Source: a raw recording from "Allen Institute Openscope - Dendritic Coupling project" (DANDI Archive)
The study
The authors ask whether coupling between distal apical dendrites and cell bodies of cortical pyramidal neurons depends on how well visual input matches predictions. Mice were habituated to visual sequences and natural movies, whose patterns were violated in later sessions.

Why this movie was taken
It is one excerpt of many sessions, not chosen for its content, so it may be uneventful. An awake, head-fixed male mouse (644972; Rbp4-Cre;Camk2a-tTA;Ai93; 162 days) on a wheel, with recorded speed 0 throughout, views movies. Layer 5 pyramidal neurons in lateromedial visual area (LM) express GCaMP6f, brighter when calcium rises. Two planes were recorded simultaneously: left, nominal depth 30 µm, aimed at apical dendrites; right, 320 µm, aimed at cell bodies. Bright cells can ghost at the same spot in the other panel. Contrast is fixed but separate per panel (gamma 0.7). Data were motion-corrected and denoised; 3 raw frames (9.5 Hz) are averaged per frame, about 0.31 s apart, 0 to 50.11 s. No scale. Movies: 'worms' reversed then forward 0.8-9.8 s; 'Touch of Evil' forward then reversed 10.8-19.8 s, reversed then forward 20.8-29.8 s; 'flower' reversed then forward 30.8-39.8 s, forward then reversed 40.8-49.8 s; 1 s blanks between. Switch times within movies are not given.

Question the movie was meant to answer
How does calcium activity in the dendritic and somatic planes vary, and relate, during forward and reversed movies?

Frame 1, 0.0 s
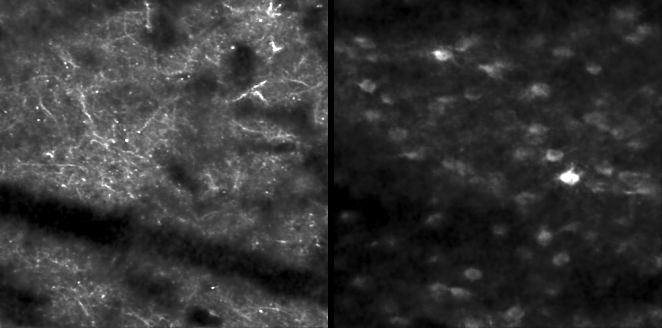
Layer 5 pyramidal neurons in visual area LM span both planes. Their cell bodies sit deep, and each sends an apical dendrite up to a tuft near the surface. In other work, somata combine largely basal, feedforward input into spikes, while tufts collect feedback from higher areas and can generate their own calcium spikes. Back-propagating action potentials and dendritic spikes couple the two ends, and the experiment asks whether that coupling shifts when visual input breaks a learned sequence.

The superficial plane holds a mesh of thin, branching processes and bright puncta, probably tuft branches and cross-sections, interrupted by blood vessels that carry no GCaMP6f, including one broad trunk. A few forked branches beside a smaller vessel stand out from the mesh, so some tuft may already be active. The deep plane holds scattered somata, several ring-like because the indicator is largely excluded from the nucleus. A branch cannot yet be assigned to a soma.

The mouse is still and this excerpt's first movie has not begun; the excerpt starts mid-session, so an earlier stimulus may only just have ended. Most somata are dim, consistent with low calcium, but two stand out. The brightest looks filled, with short processes emerging, while the other keeps a darker centre. Either could be firing, or simply express more indicator; a filled nucleus can also mark overexpression. One frame cannot separate these; changes over time will.

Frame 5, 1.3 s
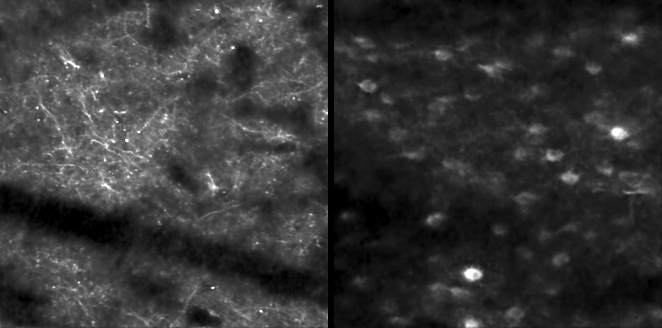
Activity shifts from one small set of layer 5 neurons to another around the start of the reversed "worms" movie. The brightest soma fades steadily over about a second, so much of its earlier signal was elevated calcium rather than high expression alone. Calcium is probably being extruded and buffered after a spike burst that preceded the movie.

At least three other somata then light up. Two clearly rise at 0.9 s and become bright and filled by 1.3 s, a delay compatible with a visual response. Another soma had already brightened at 0.6 s, nominally before onset, so spontaneous firing is also possible. Most somata barely change, indicating sparse recruitment.

In the tuft plane, bright forked branches fade largely by 0.3 s, faster than the brightest soma, perhaps because thin processes clear calcium quickly. Different short segments brighten by 1.3 s, near the time of the somatic rises. Shared timing suggests possible coupling, but cannot link a branch to a soma or distinguish back-propagation from local dendritic spikes.

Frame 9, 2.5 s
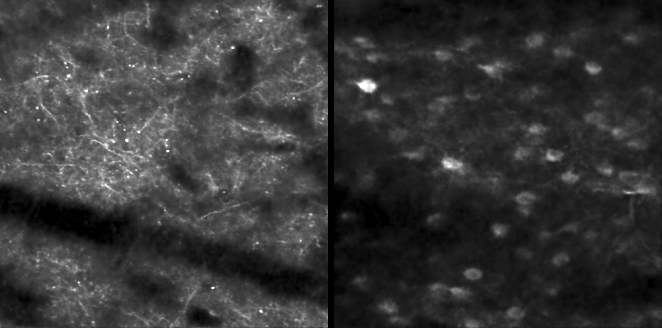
Activity passes to a different small group of layer 5 neurons while the reversed "worms" movie presumably continues. The two brightest somata fall most of the way by 1.9 s, so their firing probably stopped or dropped sharply around 1.3 s, leaving calcium extrusion and GCaMP6f unbinding to set the decay. The deeper-fading one regains a dim nucleus, so its filled look reflected saturated cytoplasmic signal rather than an indicator-filled nucleus.

Another soma roughly doubles its signal at each step from 1.9 s and is still climbing at 2.5 s, as if successive spikes were summing, whereas a neuron barely visible at 2.2 s is bright by 2.5 s, suggesting an abrupt burst. A few others rise weakly. These staggered onsets could reflect different preferred movie features or spontaneous firing.

The brightest tuft segments fade by about 1.9 s, alongside the somata. At 2.5 s only scattered puncta and faint branches brighten, with no widespread tuft event matching the new somatic rises. Weak coupling is possible, but these cells' tufts may lie outside the imaged plane.

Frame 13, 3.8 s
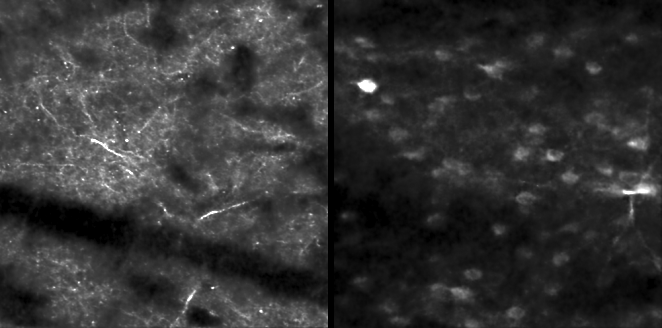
Calcium now rises together in the tuft plane and in one deep neuron. By 3.8 s, three separate tuft segments, lying on both sides of the large vessel, have brightened sharply since 3.5 s, although one had begun rising by about 3.2 s. They could be branches of one neuron sharing a global tuft event, or of several co-active cells. In the same frame, a deep structure near the edge of the imaged field and its branching processes jump in brightness. The lit branches suggest calcium entry into proximal dendrites, probably during a burst. This is the clearest coincidence between planes so far, but it does not show that they belong to the same cell or which end led.

Other neurons follow different courses. The brightest soma stays high throughout, implying continued firing, while another flares at 2.8 s and fades within a second, as after a brief burst. Many weaker tuft branches dim by 3.8 s, so the tuft event is selective.

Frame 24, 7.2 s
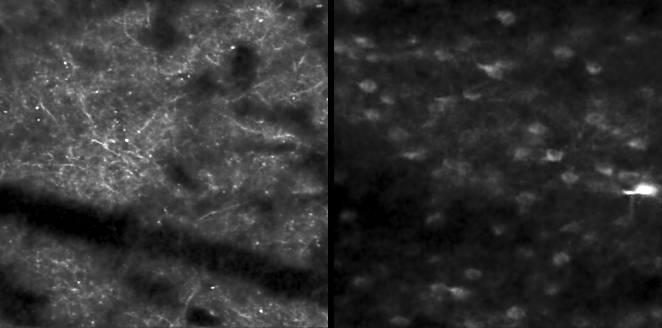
The tuft event outgrows its start and then collapses, while one deep neuron stays elevated. By 4.4 s the original tuft segments are brighter and a few neighbouring spots have joined. They fall sharply by 5.0 s and are nearly gone by 7.2 s, so their calcium entry probably ceased soon after the peak.

The edge structure is now clearly a soma with attached processes. At 3.8 s a process outshone the soma; by 4.4 s the soma had caught up, and it stays bright as its lower branch fades. Thin dendrites, with more membrane per volume, load and clear calcium faster, while renewed spiking probably sustains the soma. Its divergence from the tuft weakens the suggested pairing. A second soma, dim at 3.8 s, flares at the tuft peak and is near baseline by 5.0 s. That is a closer match in decay, but the tuft rose first, and their connection remains unproven.

The other long-active soma declines from 4.4 s, regaining its dark nucleus. A faint superficial streak directly above the edge soma is probably its ghost.

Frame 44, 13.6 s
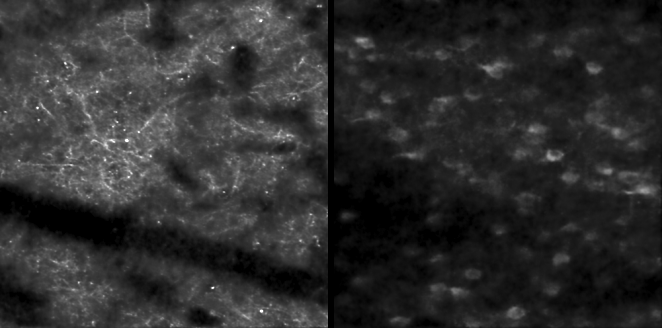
Calcium again rises in both planes at once, then activity passes between single somata as the visual stimulus changes. At 8.2 s several tuft segments, including a sharply lit fork, are bright together with one deep soma. By 9.5 s the tuft segments are gone and the soma is nearly at baseline. Each lies away from the other's mirrored position, so this is not ghosting. The fork and its companion segments are the same ones that were lit at 0.0 s, when this soma was dim. One shared rise therefore does not make them one cell; separate cells driven together, or a tuft whose soma lies outside the deep plane, fit better than a simple back-propagating burst.

The edge soma fades over several seconds, longer than GCaMP6f decay alone, so its firing probably tapered off. A round soma brightens modestly by 10.4 s, during the blank, sags, then surges to about twice that height at 11.7 s and is at baseline by 13.6 s, with no obvious tuft partner. Its first rise precedes "Touch of Evil", so that was an offset response or spontaneous firing, but the larger surge follows movie onset by about 0.9 s and could be visual. From 12.3 to 12.6 s one soma and a straight tuft segment beside a small vessel flare together, joined by a second soma, then fade by 13.6 s: another coincidence, still unpaired.

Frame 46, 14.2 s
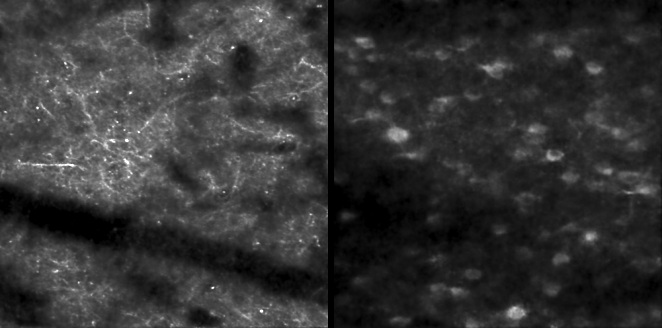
Calcium rises in both planes again as "Touch of Evil" plays, and this time the rises are graded. The round soma, dim and ring-like at 13.6 s, brightens by 13.9 s and looks filled by 14.2 s. GCaMP6f responds to a single burst faster than this, so calcium from continued spiking is probably accumulating. A straight tuft branch, faint at first, brightens along its length over the same steps. It does not mirror the soma's position, so ghosting is unlikely. A back-propagating burst or tuft spike in the same cell would fit, but the soma's larger surge at 11.7 s lit no such branch, so the pairing is doubtful.

A second deep soma and a separate forked tuft branch brighten mainly by 14.2 s, giving another loose match. Another already bright soma gains modestly, while the edge soma and several others dim. The faint background between these structures also rises across the whole of both planes and peaks at 14.2 s. The strong events are thus selective, but they ride on a brief field-wide increase, probably summed calcium in many fine processes under a shared drive, although a brightness change common to both planes cannot be excluded. Such a shared rise makes coincidence between unrelated cells more likely.

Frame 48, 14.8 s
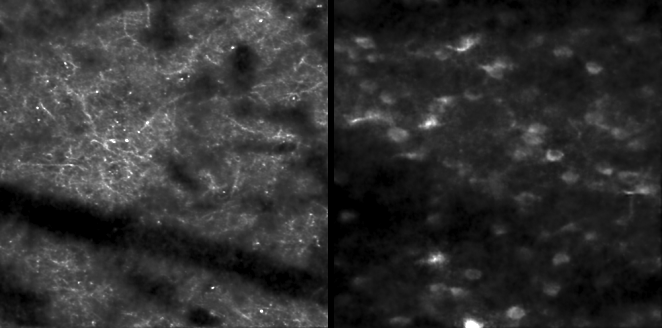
The co-active tuft branch and soma switch off together, and a different set of deep neurons takes over while "Touch of Evil" plays. The straight tuft branch loses most of its brightness by 14.5 s. The round soma dims more gradually and looks much weaker by 14.8 s, so strong spiking probably ended near 14.2 s. Their matched rise and decay fit one cell with a faster-clearing thin branch, but the branch's absence from the soma's stronger surge at 11.7 s counts against it. The forked tuft branch and another soma also fade.

By 14.5 s, two irregular deep cells, a curved process and a very bright cell cut by the field's edge have lit up; another joins by 14.8 s. Their jagged outlines suggest that proximal dendrites share the calcium rise, probably during bursts. Such close onsets could reflect a shared movie feature or local recurrent input. In the tuft plane only a short branch segment brightens slightly, so these bursts have no comparable partner there: they may propagate weakly, or their tufts may lie elsewhere.

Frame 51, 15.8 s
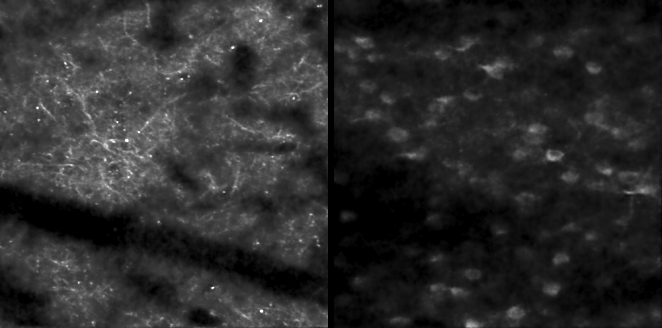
The burst group shuts down almost together, and no new ensemble replaces it while "Touch of Evil" continues. The two jagged deep neurons and the curved process lose much of their signal by 15.1 s and are mostly dim by 15.4 s. Such a steep early fall is near what GCaMP6f allows, so spiking probably stopped abruptly around 14.8 s, leaving calcium extrusion and dye unbinding. The curved process ends up fainter than the soma-like body beside it, again consistent with thin dendrites clearing faster. The cell cut by the field's edge dims more gradually, but its signal was clipped on this display, which hides the start of its decay.

The shared offset suggests that a common input ended, perhaps a movie feature, or that inhibition curtailed it. Another irregular neuron and a ring-like soma stay elevated, so the quieting is not complete. The background in both planes sinks with the burst group, by 15.8 s to its lowest level so far, so the lull is field-wide rather than confined to a few cells. No single tuft branch stands out in this decay, giving the bursts no clear partner in the imaged tuft plane.

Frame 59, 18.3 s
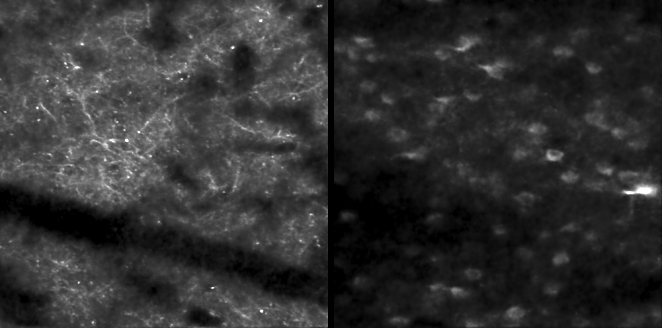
Calcium flares briefly in both planes, then one deep neuron fires strongly without a clear tuft partner, as "Touch of Evil" plays. By 16.4-16.7 s several separated tuft segments have brightened, together with a modest rise in the round soma. The segments lose most of their signal by 17.0 s, while the soma fades over the next step or two. Their positions do not mirror, so ghosting is unlikely. The round soma's stronger surges at 11.7 and 14.2 s lit none of these segments, so shared input to different cells fits better than one cell's burst invading its own tuft.

The edge soma barely changes during that flare, climbs at 17.0 s, saturates the display by 17.3 s and has lost about a third of its added signal by 18.3 s, slower than after a single burst, so spiking probably tapered rather than stopped. Its lower branch dims by 18.0 s, repeating its earlier soma-outlasts-dendrite pattern. The tuft mesh stays quiet during this rise, further weakening the pairing suggested at 3.8 s, unless this cell's tuft lies outside the plane.

At 18.3 s an irregular deep neuron and a short tuft segment brighten together, another unproven match.

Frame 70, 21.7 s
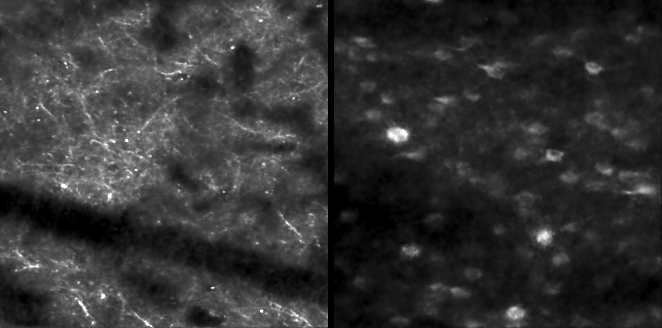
Calcium jumps in several deep neurons and scattered tuft branches soon after the reversed "Touch of Evil" begins, following a quieter stretch. Between 21.1 and 21.7 s, two dim somata brighten, one of them strongly and looking filled, suggesting an abrupt burst. Over the same steps, several tuft segments light up, mostly beyond the broad vessel, with two bright puncta just across it. None mirrors a newly bright soma, so ghosting is unlikely. The strongly bursting soma matches them best: it rises and peaks with them here, and both were faintly lit and fading together at 0.0 s. A burst back-propagating into one spreading tuft would fit, though shared visual drive to separate cells could do the same.

The brightest round soma shows only a faint creep before the movie, then climbs steeply from 21.1 s, about 0.3 s after onset, and peaks at 21.7 s. That delay suits a visual response. Its equally clear surge at 11.7 s lit none of these tuft segments, so it is the poorer candidate for them.

Earlier, an irregular neuron flares at 19.5-19.8 s and fades by 20.5 s, while the edge soma's slow decline suggests tapering firing.

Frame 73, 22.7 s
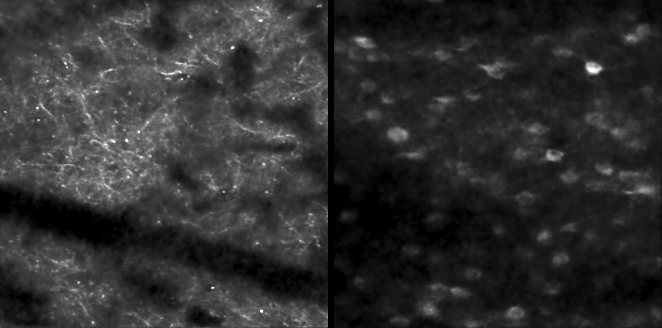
The burst group that peaked at 21.7 s shuts down, and another deep neuron takes over while "Touch of Evil" plays. Tuft segments beyond the broad vessel lose about half of their signal by 22.1 s and most by 22.4 s, whereas the active somata dim over roughly a second, so strong spiking probably ended near 21.7 s and thin branches again cleared calcium first. The brightest round soma stays evenly filled as it dims, unlike cells that regain a dark nucleus; it may hold nuclear indicator, or the plane may graze its edge.

By 22.1 s a compact soma, modest before, saturates the display and remains bright at 22.7 s, consistent with continued firing. A cluster of short tuft branches brightens in the same step, and both fade partly by 22.7 s. The cluster does not mirror the soma, so ghosting is unlikely; back-propagation or shared drive would fit. A few other somata rise later, and one, peaking at 22.4 s, already dims, with no obvious tuft partners.

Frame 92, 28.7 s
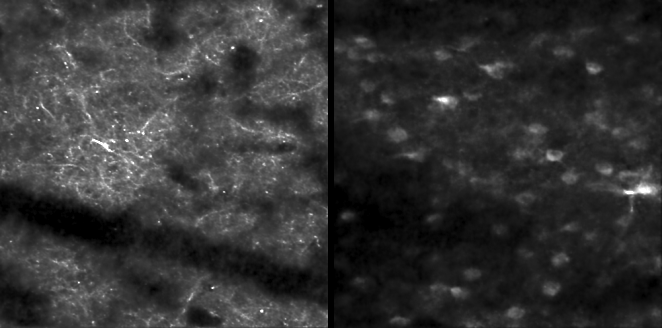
The compact soma and its candidate tuft cluster continue through a second bout of calcium entry, making this one of the stronger pairings so far. Both sag by 23.6 s and brighten again by 24.3-24.6 s. The tuft dims by 25.8 s while the soma still saturates the display, then both fall by 26.8 s. Repeated covariation favours back-propagating bursts in one cell, though shared drive could do the same. The round soma also re-brightens at 24.3 s, then fades.

An irregular soma flares at 25.8-26.2 s, subsides, and flares again at 28.4-28.7 s. The fork that accompanied it at 8.2 s stays dark both times, so that pairing now looks like chance. At 28.4 s a branching tuft segment near a smaller vessel flares as the irregular soma begins, before the edge soma has risen much. By 28.7 s the edge soma and its processes have surged, and a bright tuft stretch peaks that was also the brightest part of the 3.8-4.4 s event; its former companions beside and beyond the broad vessel rise only faintly. This is a partial repeat of that coincidence and partly revives the edge soma's pairing, despite its tuft-silent surge at 17.3 s; its coupling may vary between bursts.

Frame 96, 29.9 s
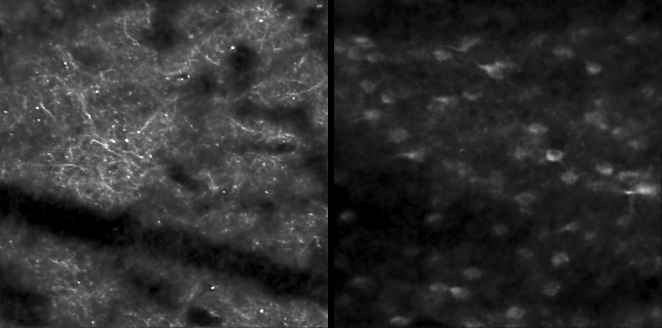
The 28.7 s burst winds down in both planes as the movie ends, leaving GCaMP6f signal to decay as calcium is cleared. The forked tuft segment loses much of its brightness by 29.3 s. The irregular soma follows a similar course and is near baseline by 29.9 s, while the edge soma dims more slowly and its lower branch fades. The tuft's decay therefore does not favour the edge soma over the irregular one. However, the edge soma's display saturation hides its early decay, and somata can outlast their own thin branches, so the pairing stays open.

A curved deep structure, probably an obliquely cut cell with a proximal dendrite, jumps in brightness between 29.0 and 29.3 s and largely fades by 29.9 s, suggesting one brief burst. No tuft branch clearly rises with it. It fired before the movie's end at 29.8 s, so it was not an offset response. Many other somata change little.

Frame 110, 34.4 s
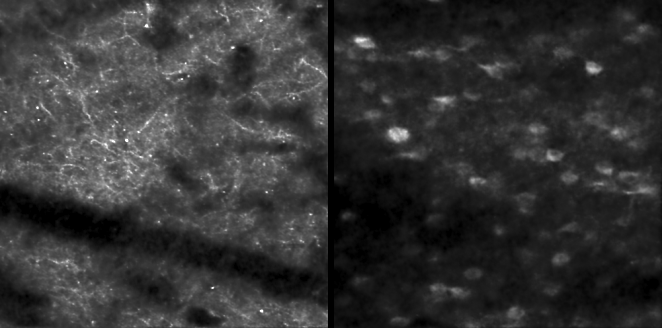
Calcium first rises in the tuft plane without a comparably strong deep partner, then in somata, early in the reversed "flower" movie. Little changes until about 31.8 s. By 32.1 s a hooked tuft segment lights up; at 32.5 s it peaks with a fork near a smaller vessel, and all have faded by 33.1 s. These are the same branches that flared at 8.2 s and were lit at 0.0 s, so they probably belong to one tuft. The irregular soma that flared with them at 8.2 s is silent now; a different, dim deep cell flickers instead, and no deep cell has been active all three times. The tuft of a neuron whose soma lies outside the deep plane is the simplest reading, though local dendritic spiking remains possible.

One round soma brightens modestly by 32.1 s, sags, then surges only by 33.4-33.7 s, after those branches have faded, so it is an unlikely source.

By 34.4 s it remains bright, and several other somata flare alongside two tuft segments. One of these segments, straight and beside a small vessel, flared at 12.3-12.6 s with the same soma that brightens with it now. That repeat favours a coupled pair over chance. The edge soma keeps dimming.

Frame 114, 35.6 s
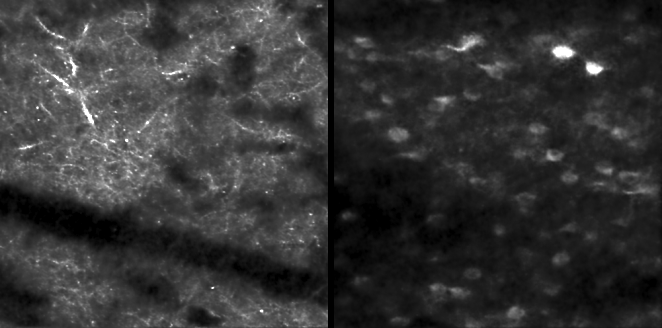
A branching tuft arbor and one deep neuron surge together, giving a strong coincidence between planes. Tuft branches converging on a common point begin to brighten at 35.3 s and are intense by 35.6 s, as expected if one cell's tuft were admitting calcium across several branches. One soma follows the same course, rising modestly at 35.3 s and saturating the display at 35.6 s. Neither mirrors the other, so ghosting is unlikely. A back-propagating burst plus tuft spike would fit, with the order unresolved. A curved deep structure also jumps at 35.3 s, but it burst at 14.8, 19.8 and 29.3 s while this arbor stayed dark; the soma, quiet until now, is the better partner.

The neighbouring soma is the compact cell of 22-26 s. It surges at 35.0 s, and the tuft cluster that tracked its earlier bouts rises with it in the same step, then dims while the soma stays saturated. A third shared onset makes this the best-supported pairing so far.

Meanwhile the round soma and several others that flared earlier dim, so activity has again changed hands. The reversed-to-forward switch time is unknown, so this surge cannot be tied to it.

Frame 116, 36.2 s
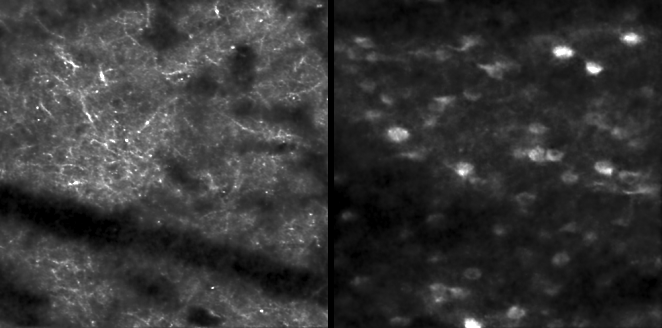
The tuft arbor shuts down while calcium rises in a new group of layer 5 neurons. The branches dim by 35.9 s and have lost most of their signal by 36.2 s, so strong calcium entry probably ended near 35.6 s. The curved deep structure fades on a similar course, but its earlier bursts without this arbor still make it the weaker partner. The two brightest somata still saturate the display at 35.9 s and have lost only about a quarter of their added signal by 36.2 s; clipping hides any earlier decay.

Two somata begin rising at 35.9 s and climb further, as continued spiking would produce. Others, including one cut by the edge of the field, rise mainly by 36.2 s, along with an already moderately bright round soma. These close onsets during "flower" suggest shared visual or recurrent drive, and the background of the deep plane rises with them. Only a few short tuft segments light up, none mirroring a newly bright soma. Two of these segments, far apart in the tuft plane, also lit at 1.3 s together with one soma that bursts again now. The repeat suggests that this cell's bursts reach its tuft, while most of the group has no visible partner, through weak propagation or because their tufts lie elsewhere.

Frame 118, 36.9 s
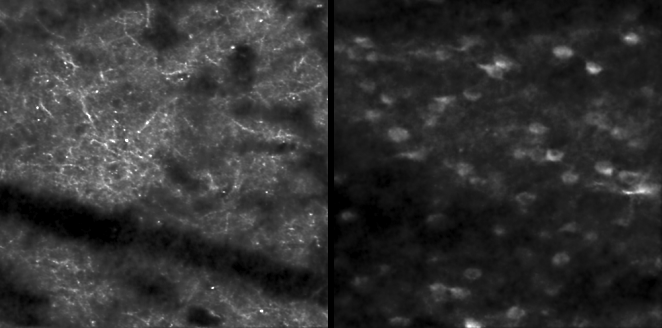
The group recruited around 36.2 s shuts down in both planes, and calcium rises in only a few layer 5 cells as "flower" continues. Most of the short tuft segments that lit with that group are largely gone by 36.6 s, and two somata, one beside a ring-like neighbour, lose most of their signal in the same step. This shared steep fall suggests their burst was brief and fits back-propagation, but a common drive ending would look the same. Another soma and one short tuft segment both peak at 36.6 s and collapse by 36.9 s, a further single match. Other somata, including the round one and those that surged at 35.6 s, dim more gradually, so earlier calcium is probably still being cleared.

An irregular deep pair brightens modestly by 36.6 s and stays lit. By 36.9 s the edge soma and its thin horizontal process brighten again, probably as a weaker burst admits calcium into the proximal dendrite, and the ring-like soma brightens slightly. No tuft branch clearly rises with them, and the stretch that accompanied the edge soma at 3.8 and 28.7 s stays dark, a second edge-soma burst without a visible tuft partner.

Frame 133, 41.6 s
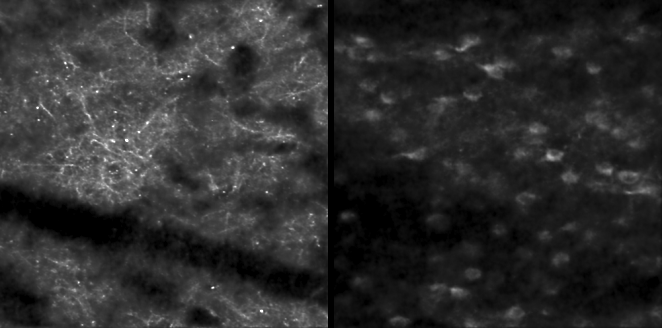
Deep layer 5 activity thins to brief bursts in one or a few cells at a time, most without a tuft response. By 37.8 s the cell cut by the field's edge and several somata have dimmed as earlier calcium clears, and the edge soma and its process fade further by 38.4 s. One member of the irregular pair dims by 37.8 s, then the other flares at 38.1-38.4 s, so the pair is probably two independently firing cells. Other somata flare with it, again briefly.

The exception comes at 38.8 s. The soma that burst at 36.2 s fires again, and the same two distant tuft segments light with it and fade by 39.4 s, faster than the soma. With 1.3 and 36.2 s, this is their third joint event, and larger somatic signals again come with larger tuft signals. A cell whose bursts reach its own tuft fits well, though no branch has been traced.

At 40.0 s, in the blank, no soma stands out as newly active, so this movie's offset evokes no obvious response here. By 41.0 s a curved deep cell and two weaker somata light up, then largely fade by 41.6 s. The timing fits an onset response to forward "flower", but firing could have begun in the blank. One of the weaker somata is the cell that burst at 21.7 s, and the tuft segments beyond the broad vessel that rose with it then rise faintly with it again.

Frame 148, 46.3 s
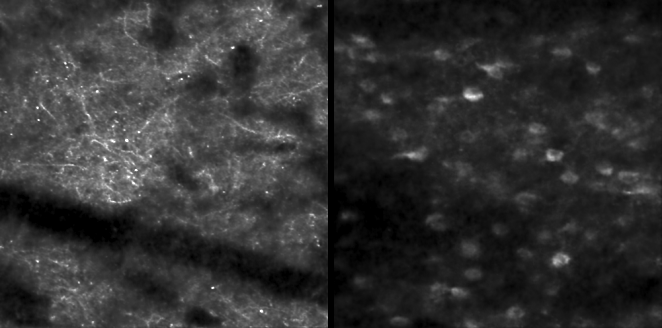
Two layer 5 neurons burst repeatedly but independently as the last "flower" movie plays, with only slight matching tuft activity until the end. A tapered cell, its attached process and a cup-shaped soma are all bright by 43.2 s. The tapered cell dims by 44.1 s, flares harder at 44.8 s and falls again by 45.4 s. The cup-shaped soma instead declines steadily to near baseline by 45.4 s, then flares again at 46.3 s. They may share an early drive, but differ in input or excitability thereafter. The process brightening with its soma suggests bursts that load the proximal dendrite.

Two other deep cells light up at 43.8-44.1 s and fade by 44.8 s, while a few small tuft spots flash at the same time, another single match. At 46.3 s a round soma, different from the earlier one, flares with the cup-shaped one, as a beaded tuft segment beside the broad vessel brightens. It mirrors neither soma. Because the cup-shaped cell's first burst lacked a clear tuft partner, this round soma is the slightly better candidate, though coupling could vary between bursts.

